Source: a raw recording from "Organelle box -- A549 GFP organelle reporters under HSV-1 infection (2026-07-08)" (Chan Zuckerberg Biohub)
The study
Live A549 human lung adenocarcinoma cells, each well carrying one GFP-tagged organelle marker, are left uninfected or infected with mCherry-tagged herpes simplex virus 1 (HSV-1) at MOI 3 and filmed on a spinning-disk confocal.

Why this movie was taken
It is one uninfected control field (well A5) of 14 for this marker, for comparison with 21 infected fields. It was not chosen for what it shows and may be uneventful. Top left: GFP-tagged ATP1B3, a plasma membrane marker, as a maximum projection that may not span the cells' whole depth. Top right: label-free phase, one plane, reconstructed from brightfield. Bottom left: the virus's mCherry channel, one plane, which reports infected cells; no virus was added here. Bottom right: Hoechst (DNA), one plane. Seven frames, at 0, 3, 6, 9, 12, 15 and 18 h after virus was added to the infected wells; 0.351 µm per pixel. Cells can move, divide or detach unseen between frames. Fluorescence is shown with gamma 0.7 and fixed contrast, and the brightest parts can saturate. Bleaching, drift and focus are uncorrected. Fields of one well may overlap and are not independent replicates.

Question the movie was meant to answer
Without virus, what happens over 18 h to the cells' number, shape, ATP1B3 signal and nuclei, if anything?

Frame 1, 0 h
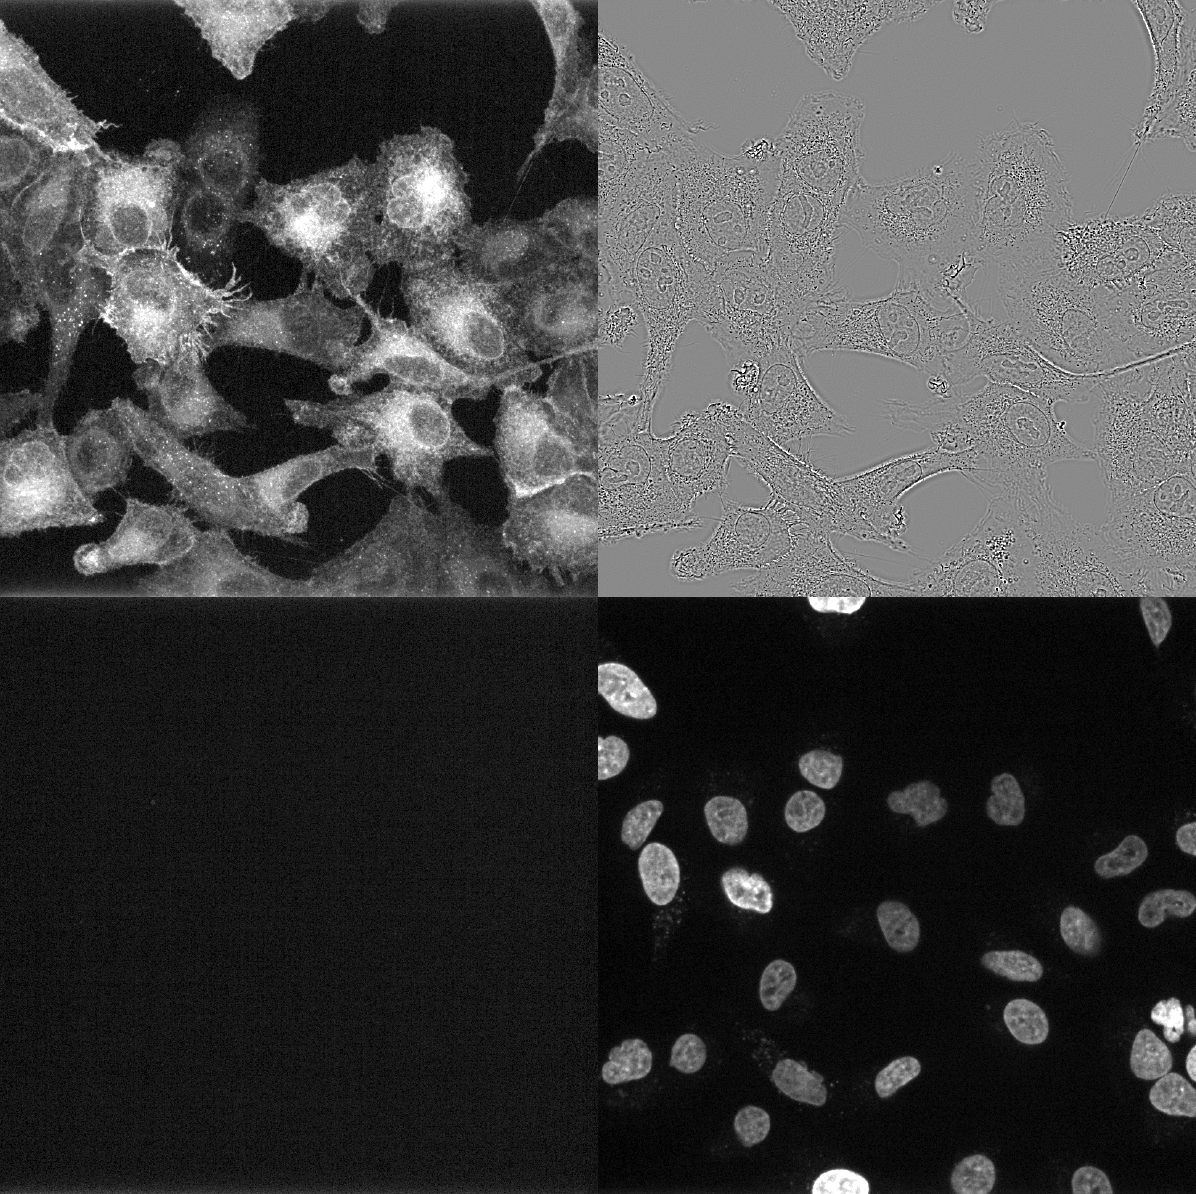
These A549 cells, an epithelial-like lung adenocarcinoma line, are attached, spread and mostly in interphase, forming a patchy layer that leaves somewhat over a quarter of the substrate open for spreading, migration or division. ATP1B3 is the β3 subunit of the Na⁺/K⁺-ATPase. From other work, β subunits pair with the catalytic α subunit in the ER and help the pump mature and reach the cell surface [PMC8192048], where it exports sodium and imports potassium.

Tagged ATP1B3 marks cell margins, contacts and fine, finger-like projections, which may be filopodia or retraction fibres. It also rims several nuclei and concentrates beside them, probably in the ER and Golgi as newly made protein, though the projection overlays surface membrane on these pools. Scattered puncta are plausibly endosomes or lysosomes. The signal differs greatly between neighbours, so cells probably express different amounts of the tagged protein.

Hoechst shows about 33 nuclei, counting those cut by the field edge, mostly smooth ovals, with some indented or lobed and no clear metaphase or anaphase figure. A small, very bright, crumpled nucleus at the field edge lies beside a similar one cut off by the edge. They could be newly divided sisters, or misshapen or dying nuclei. The mCherry channel has no cellular signal, as expected without virus. This field sets the baseline for how growth, movement, turnover and imaging alone alter cells over 18 h.

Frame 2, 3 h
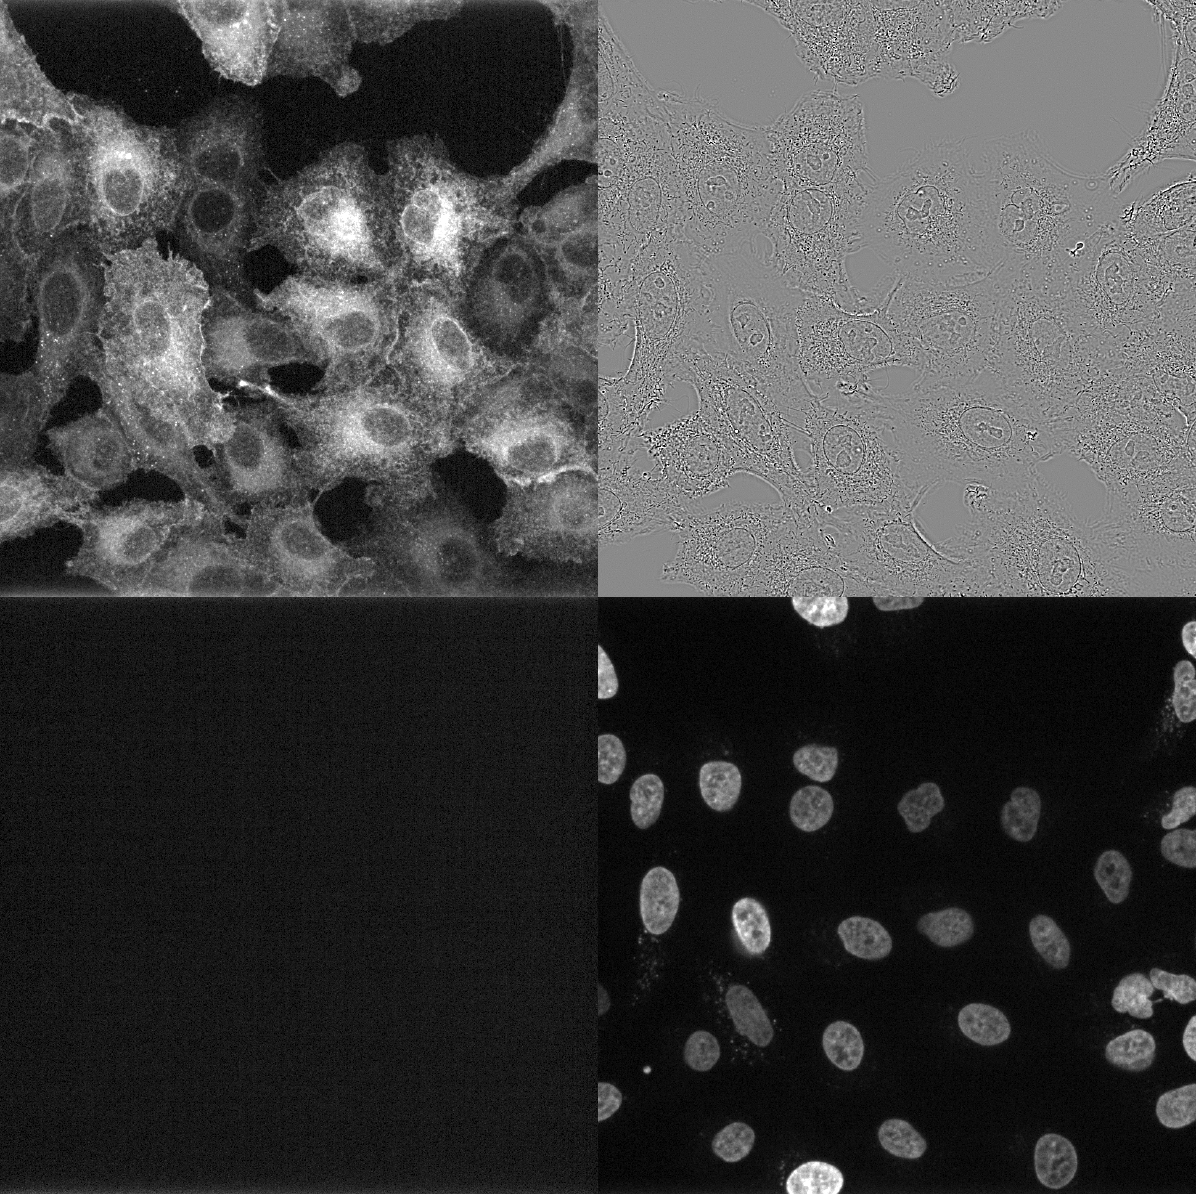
The cells spread and crawled into the open substrate, turning a loose patchwork into a more continuous sheet and cutting the uncovered area from about 28% to 18% of the field. In the centre and lower field, several narrow cells with knobbed tails have given way to broader, flatter ones, and the gaps between them have shrunk, while a large gap remains above. Actin-driven protrusion with new adhesions probably powers this, perhaps partly as recovery from handling before imaging.

The strongly ATP1B3-positive cell with long marginal fingers now has a broad, scalloped edge, suggesting that protruding lamella has replaced many fingers that were either filopodia or retraction fibres. Perinuclear ATP1B3 persists, so the pump's presumed secretory pool shows no obvious loss.

Nuclear number stays near 34, with no mitotic figure, so spreading rather than division explains most of the added coverage. The two crumpled nuclei at the field edge have enlarged and dimmed without fragmenting, and short Hoechst strands now visibly join them. They are therefore more likely early-G1 sisters whose DNA did not separate cleanly than dying nuclei. mCherry remains absent.

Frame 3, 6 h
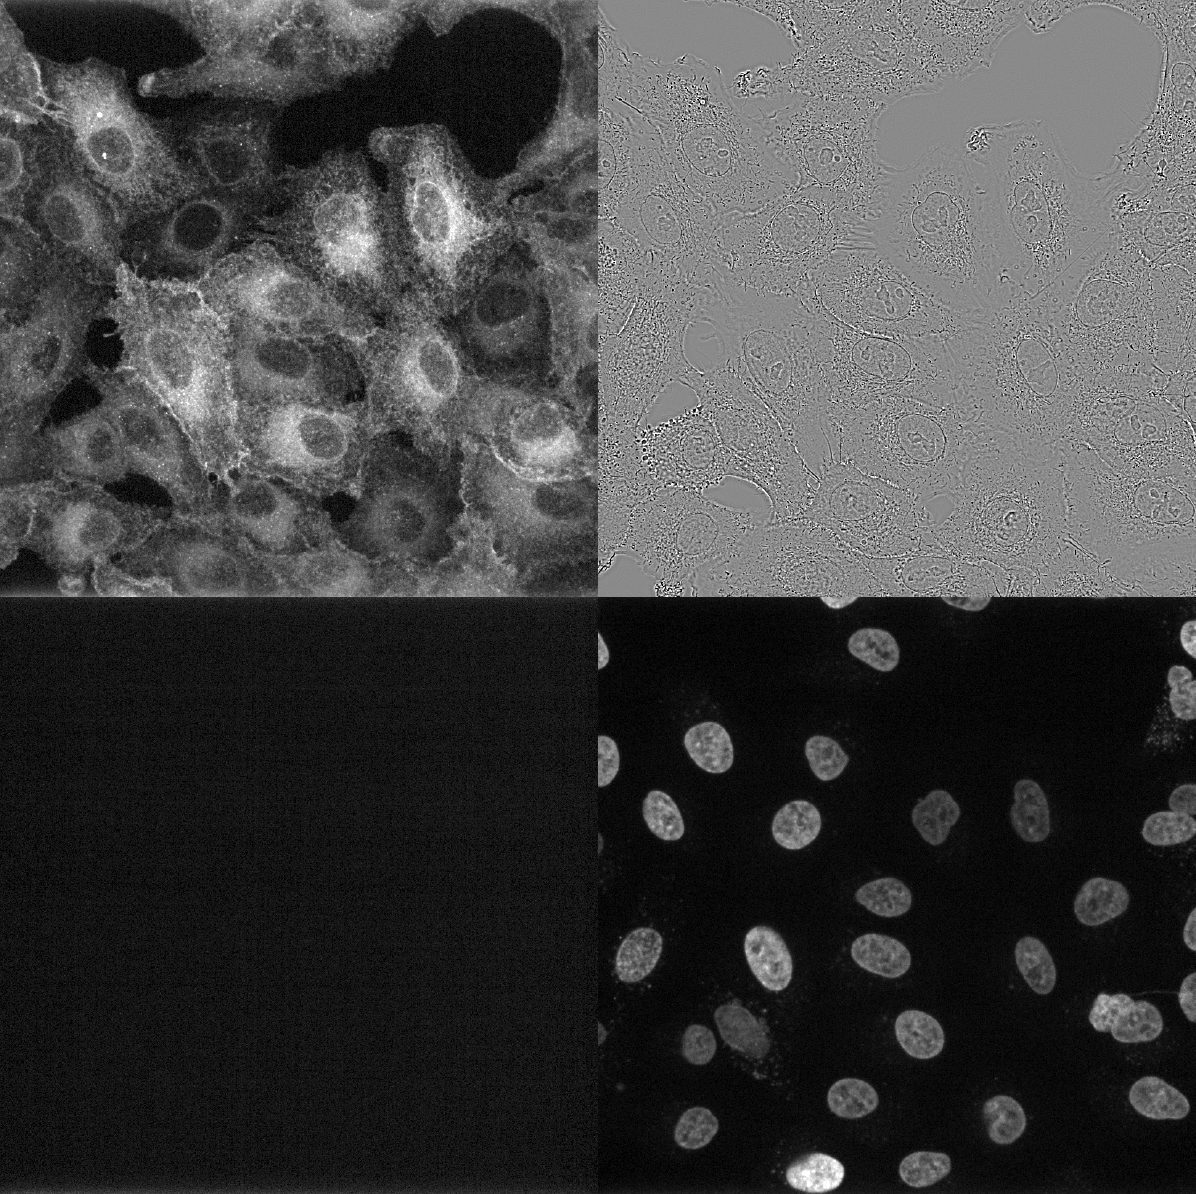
The cells keep migrating and changing neighbours, and the sheet closes more of its holes, leaving about 12% of the field uncovered. Cells along the upper edge crawl down into the large gap and split it in two, one reaching out a long arm with a knobbed tip. In the centre, a cell that had a bright ATP1B3-rich process has moved toward where it pointed, and the process is gone, so it was probably leading rather than trailing. Two neighbours that sat side by side are now stacked, so contacts remain loose enough for cells to slip past one another. The strongly labelled, scalloped cell has narrowed to a tapered end with short fingers.

Nuclear number is still about 35, with no mitotic figure, so movement still explains the closure. The lobulated nuclei at the field edge have moved apart, and the short strands between them have become one fine Hoechst thread about 18 µm long. This is probably a chromatin bridge drawn out between daughters of an earlier faulty division, and supports misshapen rather than dying nuclei. In other human cells, bridges can likewise stay unbroken into the next interphase [PMC8505897]. ATP1B3 keeps its distribution, and mCherry stays absent.

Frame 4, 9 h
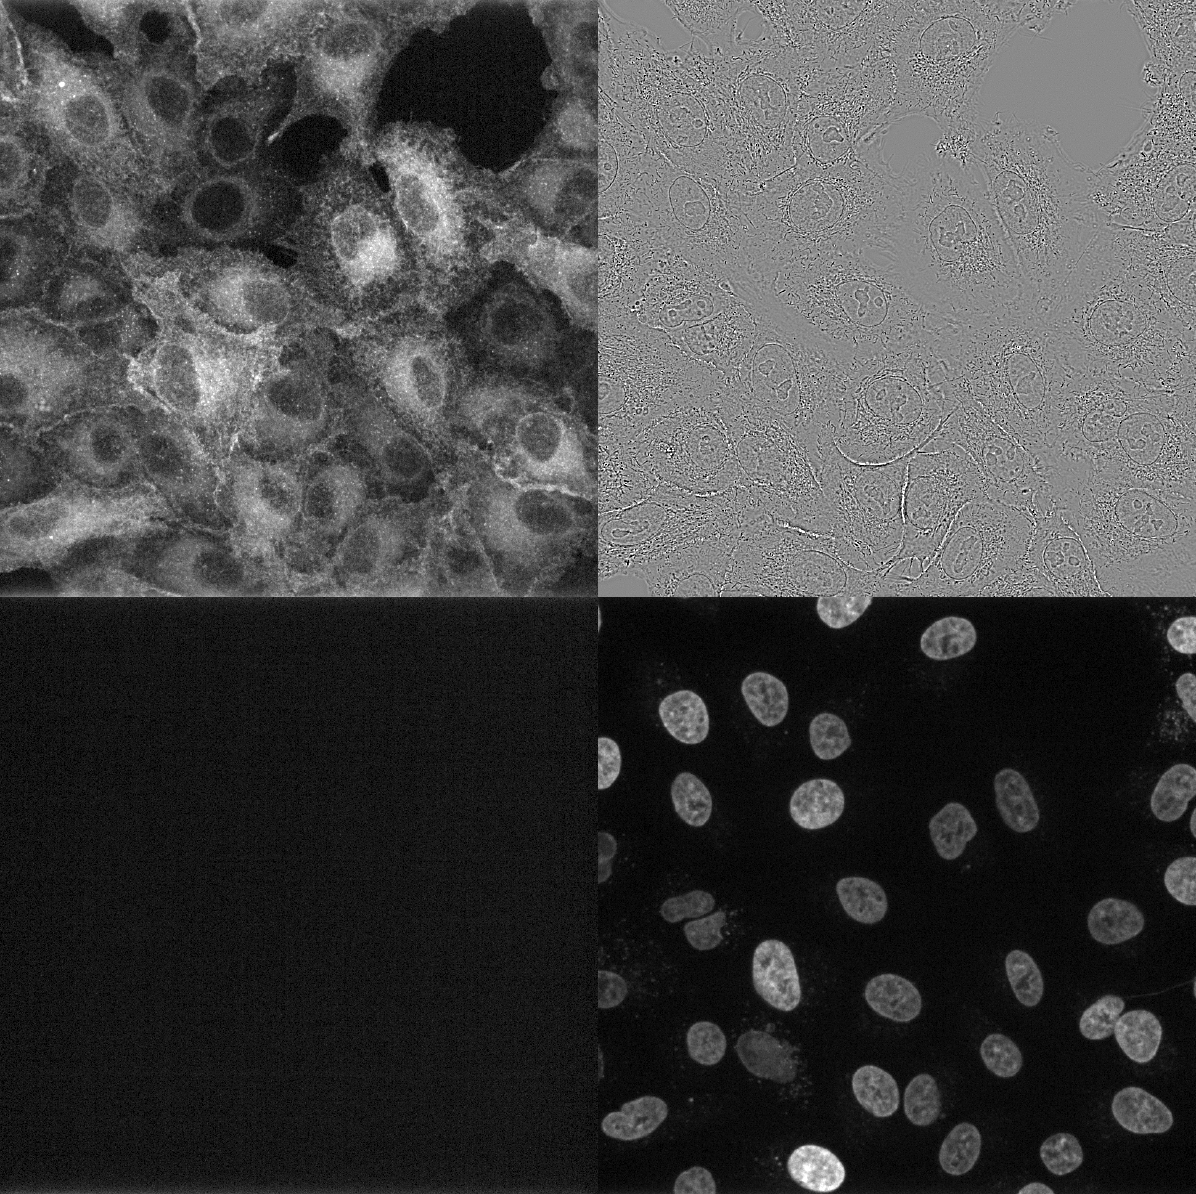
The sheet closes further because cells crawl into its open spaces, with only about 7% of the field now uncovered. The cell that had reached out a long arm has probably pulled its body after it: a nucleus now sits near the former tip, roughly 42 µm from its likely earlier position, so the arm acted as a leading process. A neighbour has moved down into the large gap and its narrow end reaches the cells below, splitting off a smaller hole. Most of the lower-left holes have closed.

The count rises from about 35 to about 40 nuclei. To the left of the scalloped cell, where one large, finely granular nucleus lay nearby at 6 h, two smaller, dimmer nuclei now lie pressed together. They are probably daughters of a division missed between frames. Small, closely spaced nuclei in the lower centre could include others, but cells also cross the field edge and no mitosis is visible. Sharp phase ridges there suggest thickened or overlapping margins as cells crowd.

The Hoechst thread persists, supporting a chromatin bridge, while the nucleus at its end has become much smoother, arguing further against death. ATP1B3 remains perinuclear and marginal; mCherry stays absent.

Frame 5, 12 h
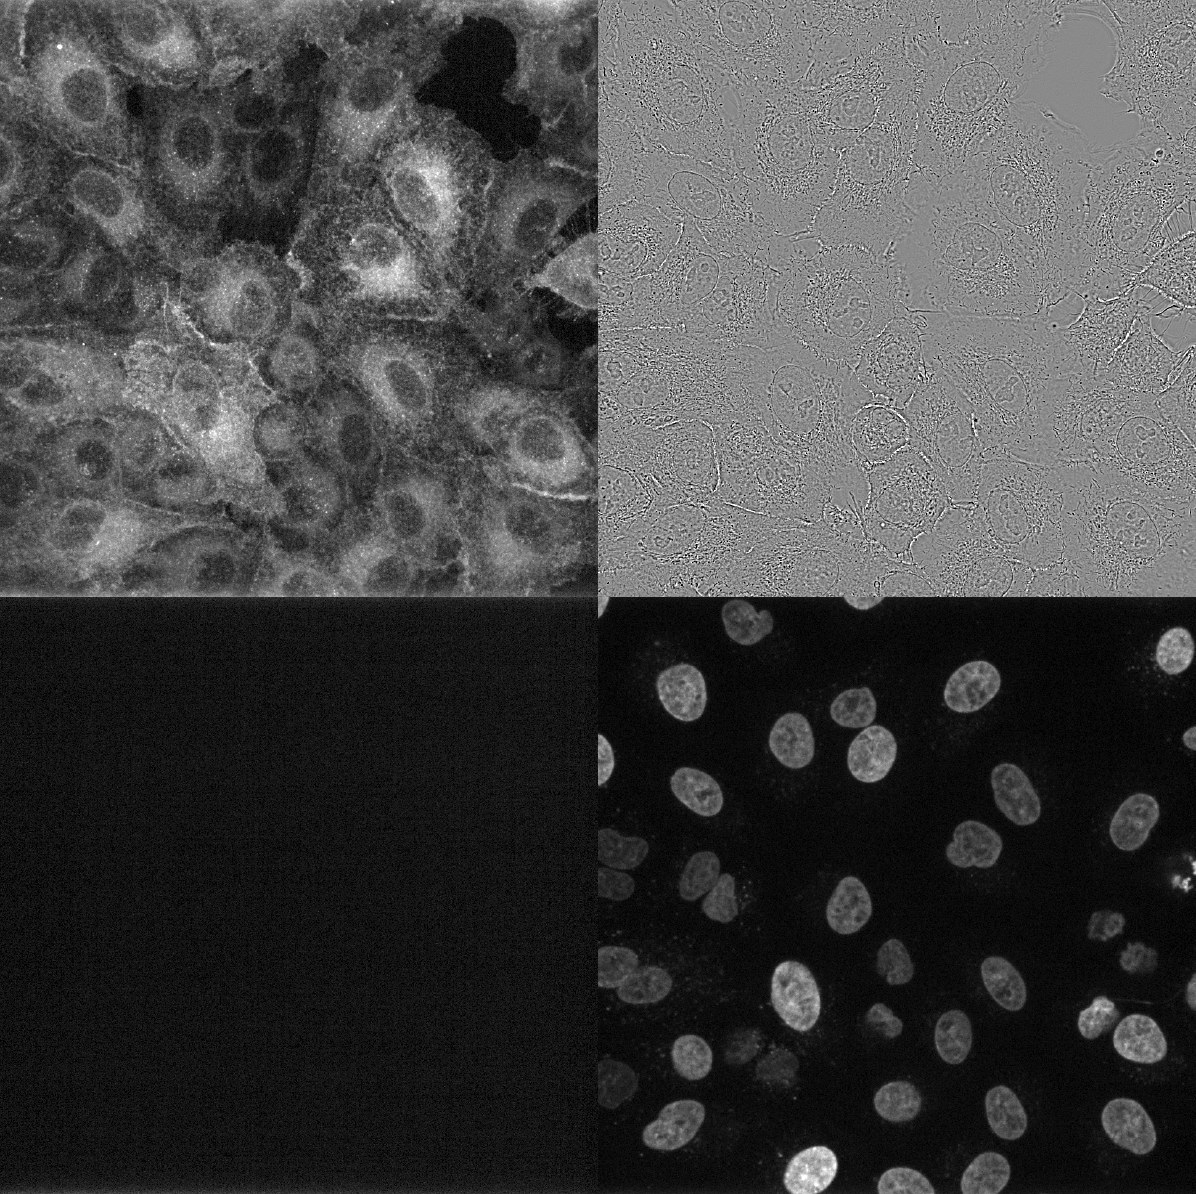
Cell division now clearly joins migration in filling the sheet. Nuclei rise from about 40 to about 44, and in the lower centre and lower right, sites that each held one large oval nucleus now hold a close pair of small, crumpled ones. The central pair occupies small, compact cells with sharp phase edges, so these are probably early-G1 daughters whose nuclei are still expanding and whose bodies are still respreading. A faint lower-left pair may be a third division. Daughters in the right-hand pair are as weak in ATP1B3 as the cell they probably came from, as expected if both inherit its expression level.

At the right edge, an ATP1B3-bright cell has contracted on retraction fibres, opening gaps beside it, around very bright, irregular DNA. This could be mitotic rounding with condensed chromosomes or apoptosis.

The large gap halves to roughly 1,100 µm². The chromatin thread persists, but its nucleus is crumpled again, so the smoothing at 9 h was temporary. mCherry remains absent.

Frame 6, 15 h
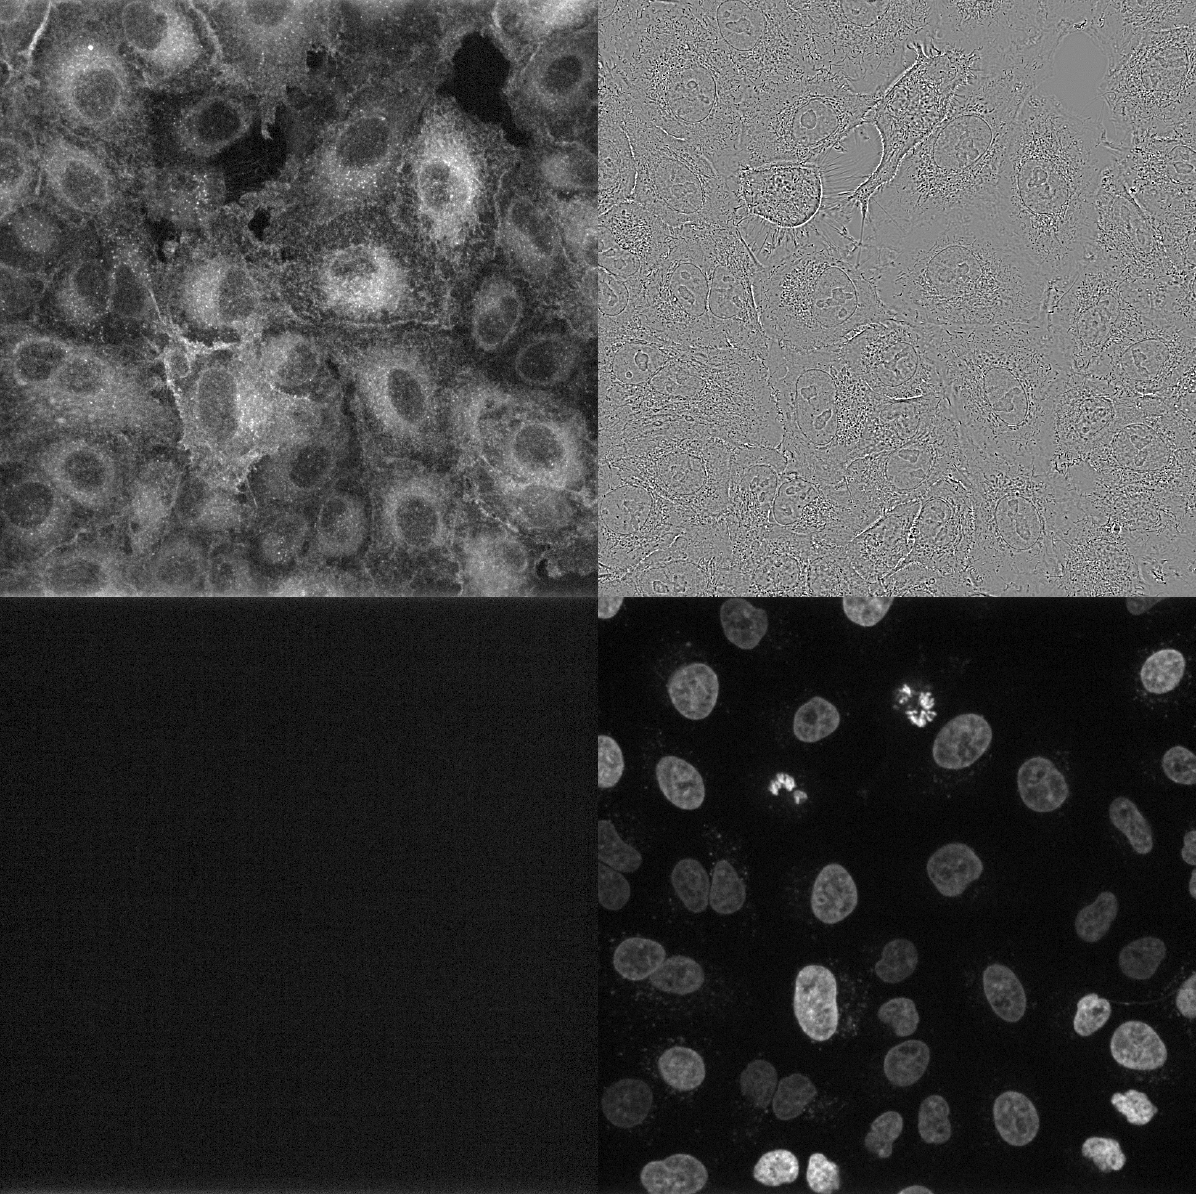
Mitosis is now visible directly. In the upper centre, two of three neighbouring nuclei have become clusters of bright, separate chromosomes, one in a ring-like rosette, so these cells are probably in prometaphase. One cell is compact and rounded, the other narrow and contracted. As their margins withdrew, they left retraction fibres and a gap between them, a local reversal of sheet closure.

The bright DNA seen at the right edge at 12 h has given way to two small nuclei, and the cells there have respread over the gaps, making mitosis much likelier than apoptosis. Near the bottom, two single nuclei have each been replaced by a bright, crumpled pair, and a third pair may also be new daughters, so the count rises to about 48. The 12 h pairs are mostly larger and smoother, as expected of G1 nuclei re-expanding.

Elsewhere the large upper gap shrinks through spreading. ATP1B3 stays perinuclear and marginal, the chromatin thread persists, and mCherry remains absent.

